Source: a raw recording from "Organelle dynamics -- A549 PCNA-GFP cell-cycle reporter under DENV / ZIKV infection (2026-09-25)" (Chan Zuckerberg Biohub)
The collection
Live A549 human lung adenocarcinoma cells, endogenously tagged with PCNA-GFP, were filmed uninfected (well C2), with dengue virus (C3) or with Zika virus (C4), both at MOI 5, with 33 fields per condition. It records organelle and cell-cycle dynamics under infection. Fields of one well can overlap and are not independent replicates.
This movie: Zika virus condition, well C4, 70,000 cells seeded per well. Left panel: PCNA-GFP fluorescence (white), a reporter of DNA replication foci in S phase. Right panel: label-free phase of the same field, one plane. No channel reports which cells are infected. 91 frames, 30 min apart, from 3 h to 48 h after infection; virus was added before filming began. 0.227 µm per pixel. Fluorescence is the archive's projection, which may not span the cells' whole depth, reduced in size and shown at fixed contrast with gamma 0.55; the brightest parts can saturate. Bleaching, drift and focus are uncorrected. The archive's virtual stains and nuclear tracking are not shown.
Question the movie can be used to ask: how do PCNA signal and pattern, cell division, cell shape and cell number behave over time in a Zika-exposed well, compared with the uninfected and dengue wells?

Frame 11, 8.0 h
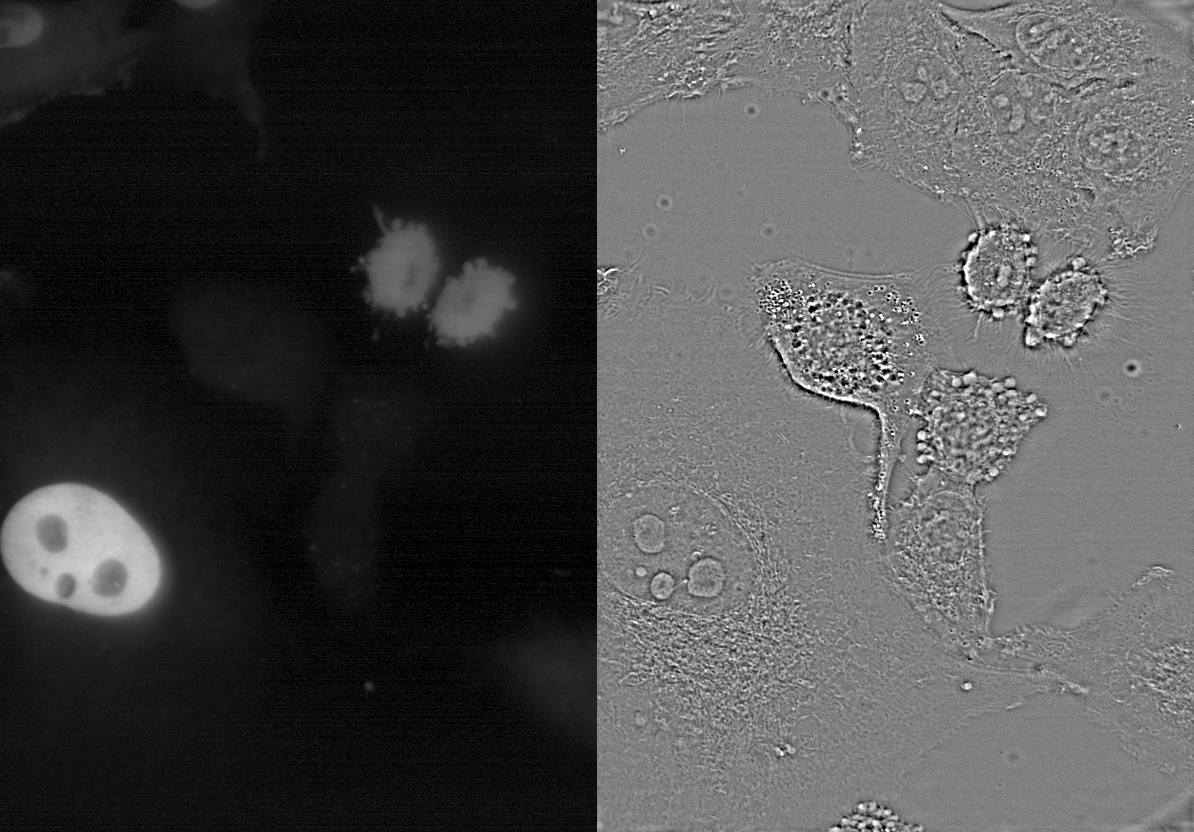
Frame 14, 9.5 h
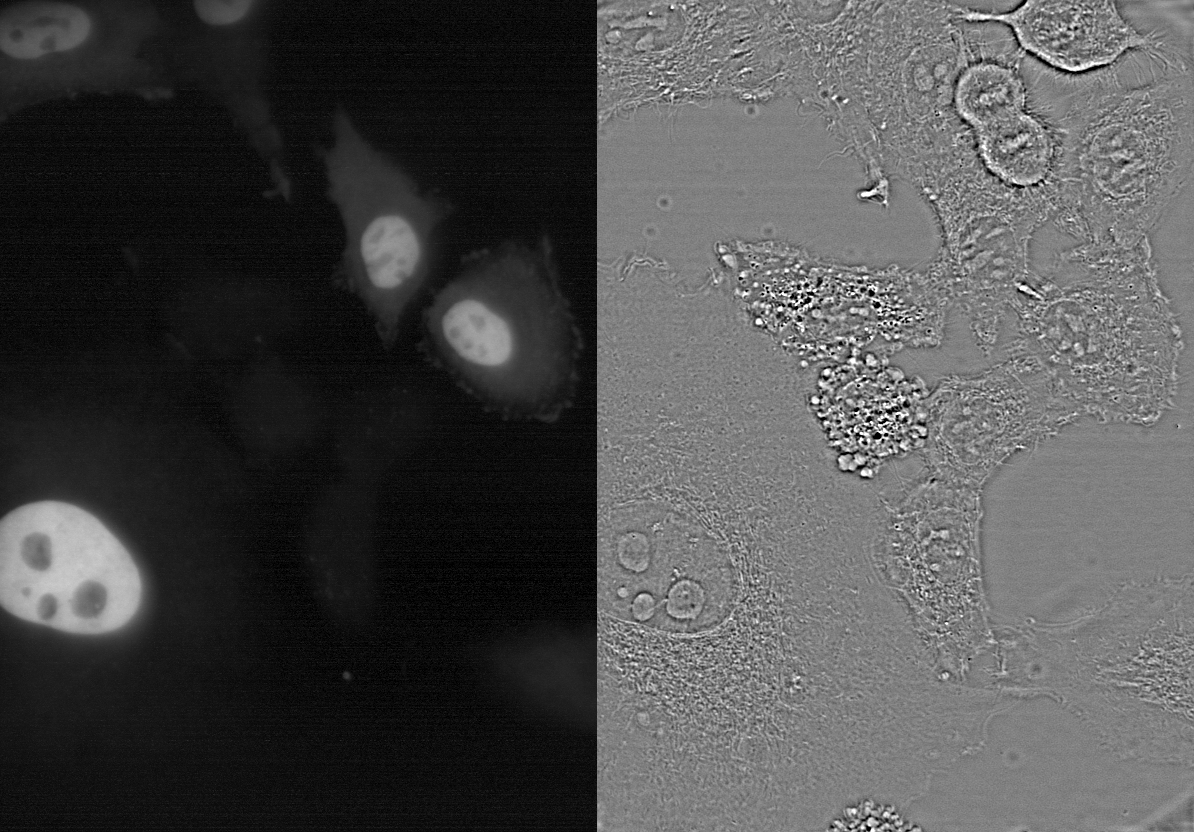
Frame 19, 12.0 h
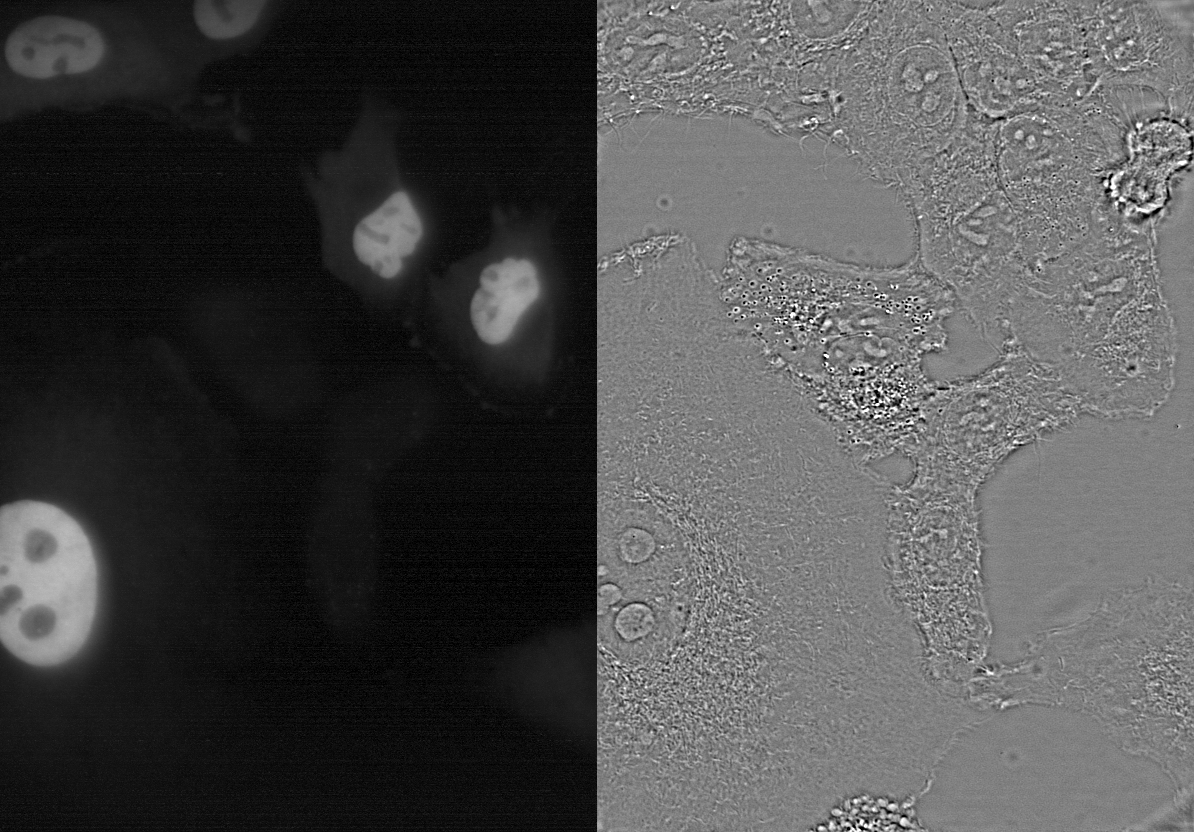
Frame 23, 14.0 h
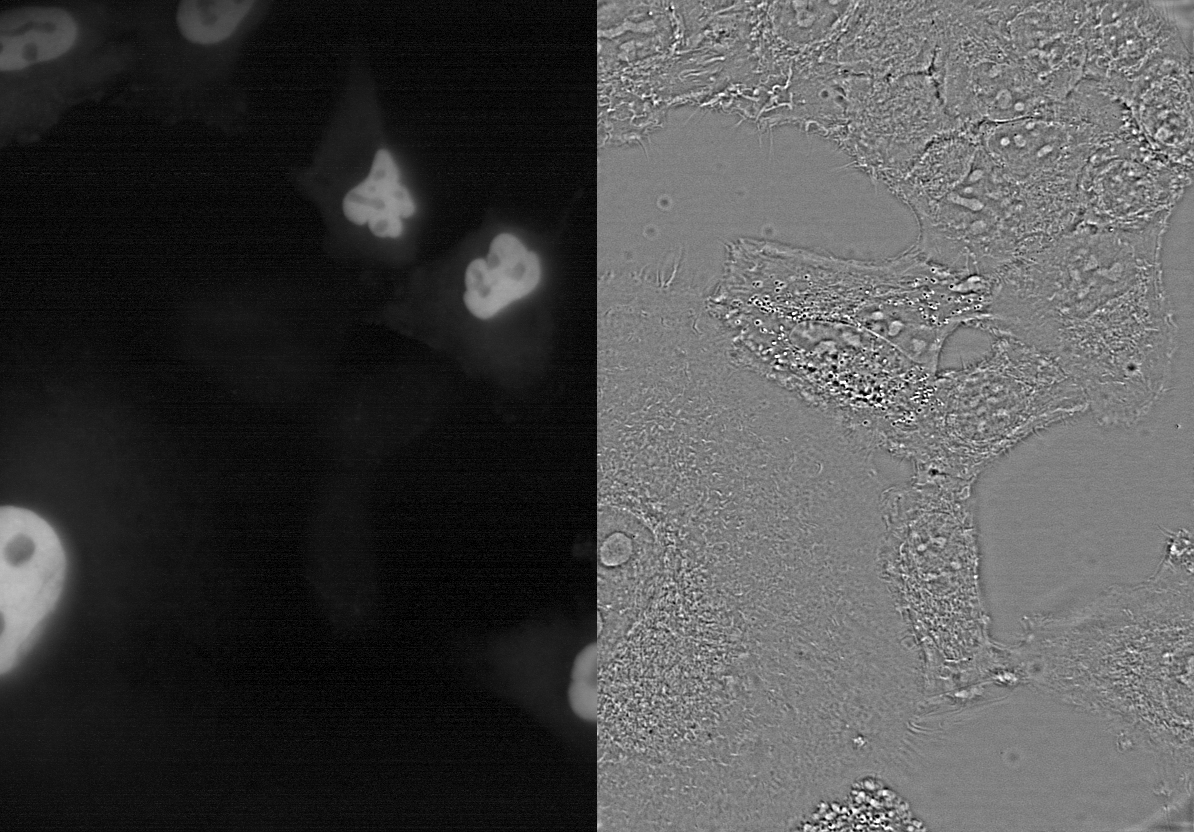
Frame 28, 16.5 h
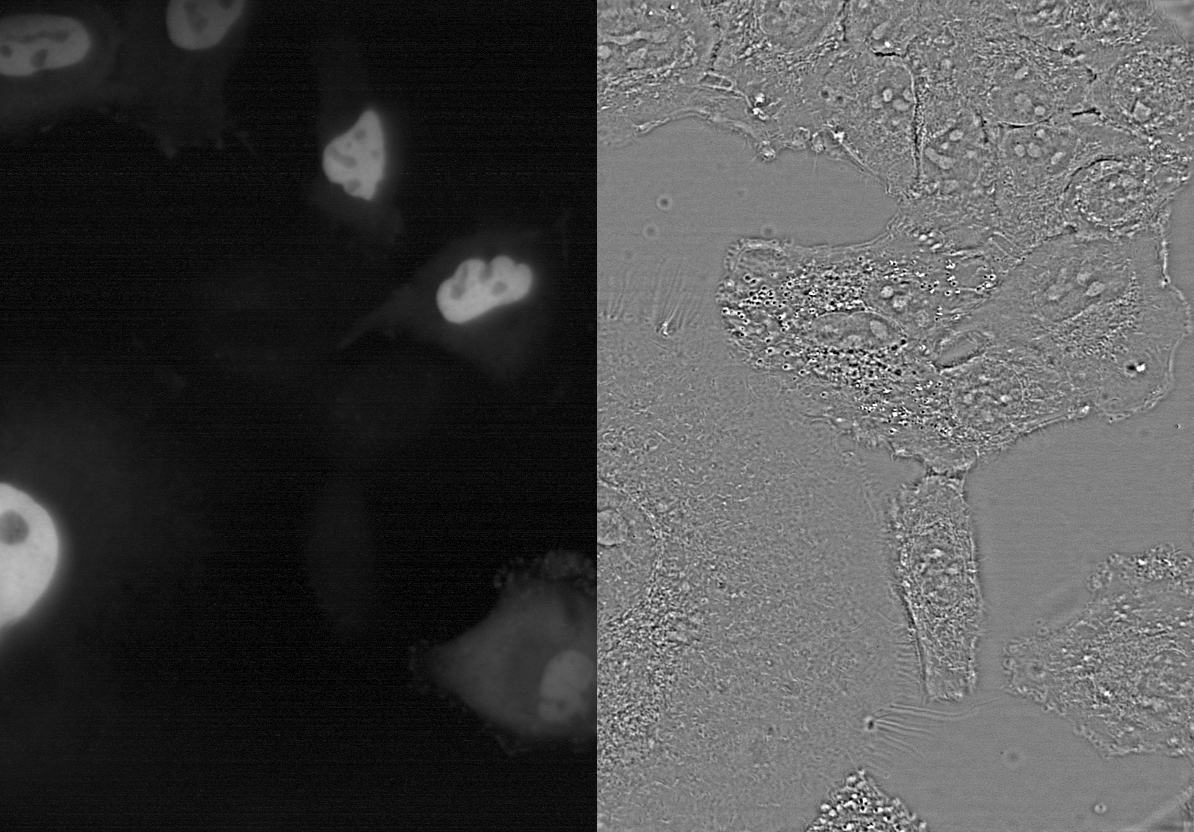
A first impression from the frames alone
Both daughters fail to show S phase for about 27 h and 40 h, although their mother replicated and divided after virus was added. Seen: neither nucleus shows replication foci while in view. One leaves by 35 h and the other collapses at 47.5 h. The mother's foci were bright under the same imaging, so the tag can report foci in this lineage. The earlier notes put uninfected daughters at 6-11 h from division to foci. Inference: prolonged G1, quiescence or stress arrest is set at or after this mitosis. Because both sisters share it, the decision may be inherited from the mother. One lineage cannot show that the virus is responsible.

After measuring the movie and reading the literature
Two sister cells stopped copying their DNA
In a Zika-exposed well, both daughters of one dividing lung cell showed no DNA-copying spots for about 27 and 39 hours, but 2 of 18 daughters followed in uninfected wells paused for 25 hours or more, so the pause alone cannot be blamed on the virus.

First, what could not be tested: which cells were infected, whether p21 or DNA damage was raised, and whether birth-time-matched pairs differ between wells. So the cause of what follows is open.

A cell in the Zika-exposed well was copying its DNA when filming began (bright PCNA foci, 3.0-5.5 h), passed through a smooth G2 and divided at 7.5-8 h. Neither of its two daughters showed replication foci again. The lower was followed to 47.0 h and then collapsed; the upper was followed to 34.5 h and left the view. A focus index separated the mother's S phase (0.48-0.63) from her G2 (0.10-0.11). The lower daughter stayed at 0.12-0.18, with a slow rise that noise does not fully explain. The upper reached 0.30 late, where zoomed frames show one bright bleb on a smooth nucleus. The mother's S texture, dimmed to the daughters' brightness, remained easy to detect; only strong blur brought it close. Nuclear PCNA fell and the lower nucleus, after growing by 20%, shrank again. Some of the PCNA fall may be bleaching.

Is it unusual? Of 18 daughters from nine uninfected divisions, 16 showed foci within roughly 5.5-14 h. Two did not: one in C2_0151 for 39 h (about 28 h wholly in view), one in C2_0070 for 25 h. Long pauses therefore occur without virus. In both cases the sister replicated, whereas here neither did.

A second Zika field holds two more pairs without foci in either sister. In one, a daughter collapsed at about 13.5 h and its sister stayed focus-free for about 32 h; the other was followed for about 17 and 21 h. A third, presumed pair replicated and divided, and two of its four daughters began replicating, so the well is not blocked. Both-sister failure is thus 3 of 3 early-born Zika pairs against 0 of 9 uninfected pairs at a 14 h cut-off, but 1 of 9 at 13.5 h, and that one is the only uninfected pair born equally early. The dengue field has a fast daughter (about 6 h) and a presumed pair that waited at least 18-21 h.

The best reading is a prolonged G1/G0 of a known kind. In unperturbed RPE1 cells, damage from the mother's S phase raises p21 and links daughters' fates (PMC5364389); lung cancer lines with wild-type TP53 enter p21-dependent quiescence (PMC11876327). That the mother set the fate here is inference; a virus effect is possible but unproved with one well per condition. The record does not report it, and searches found no equivalent Zika study.

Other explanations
1. Spontaneous p53/p21-type arrest carried through the mother (part of the 75%). For: described in unperturbed RPE1 and in lung cancer lines including A549; 2 of 18 uninfected daughters here. Against: 0 of 9 uninfected pairs had both sisters beyond 14 h; no p21 or damage marker.
2. Culture stress or mitotic error (part of the 75%, not separable). For: lobed, blebbed nuclei and death at 47.5 h. Against: lobed nuclei also replicate in uninfected cells (C2_0151 d2a, C2_0070 d).
3. Zika-driven arrest of both sisters (about 20%). For: pairs X (f8) and Y (f12) in C4_0004 also lack foci; late death is widespread in this well. Against: other daughters in that field enter S; infection status unknown; n = 3 pairs in one well, follow-up cut by death or frame edge; time-matched uninfected pair also slow.
4. Foci missed through dimming, focus or projection (under 5%). Against: detection test in a check. For: only that strong blur brings S values down to 0.21-0.26, and raw planes are unavailable.
5. Arrest in G2 after an unseen S phase (under 3%). Against: continuous view from mitosis, falling PCNA. For: the lower nucleus grew 20% at first.
6. Bleaching as cause of the PCNA fall (part). For: the large nucleus in the same movie also fell, 471 to 382 by f55. Against: uninfected C2_0070 a stayed at about 190-250 from f52 to f85 apart from one low frame (106, f70). The falls here are larger but not cleanly attributable.

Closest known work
Nearest: PMC5364389 (opened, passages): unperturbed RPE1 with tagged PCNA; 22% (50/222) of cells in one experiment enter post-mitotic G1 arrest, linked to damage inherited from the mother and p21; sister p21 (R=0.81) and G1 length (R=0.53) correlate; single-sister arrest attributed to asymmetric inheritance. Same: sister-linked long G1 read by PCNA. Differs: cell type, no virus, markers measured.
PMC11876327 (opened, passages): TP53 wild-type lung cancer cells can enter p21-dependent quiescence downstream of replication stress; A549 with endogenously tagged PCNA is among the lines. No virus; no sister comparison in the passages read.
Abstract only: PMC10359942 (mothers short of glucose pass quiescence to daughters through p21); PMC5464964 (endogenous PCNA reports entry to quiescence); PMC5966567 (Japanese encephalitis virus induces G1 arrest and CHK2); PMC3360651 (RSV matrix protein, G1 arrest in A549); PMC9093132 (Zika, DNA damage and mitotic catastrophe in neural progenitors).
What is left as new: only the setting, one Zika-exposed A549 sister pair filmed with PCNA (plus two shorter pairs). Four searches found no such study, which is a limited search.

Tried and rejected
Missed dim foci: rejected by dimming and blurring the mother's own S texture. Late S onset in the upper daughter: rejected for f51-56 (bleb); f57-63 less secure. 'Uninfected daughters always replicate in 6-11 h': rejected; 16 of 18 did so in about 5.5-14 h, 2 did not in 25 h or more. My first count of 16 daughters and 8 pairs was wrong on re-adding: C2_0221 2 pairs, C2_0151 4, C2_0070 3 = 9 pairs. Pairs born late and cut off by the end of filming, and one other C2_0070 pair, were not counted. Lobing as a sign of arrest: rejected. Some automatic tracks jumped to a neighbour (C2_0221 d1R and d2b, C2_0151 d1, C2_0070 d late, C3_0018 a/b, C4_0004 a/b after death); those stretches were read by eye. C4_0004 pairs X and Y were followed by eye, partly at the frame edge. The C2_0151 sister leaves the frame at about f42; that it is the cell dividing at f75 is probable, not proved. Overlap between the main field and C4_0004 was not formally tested.

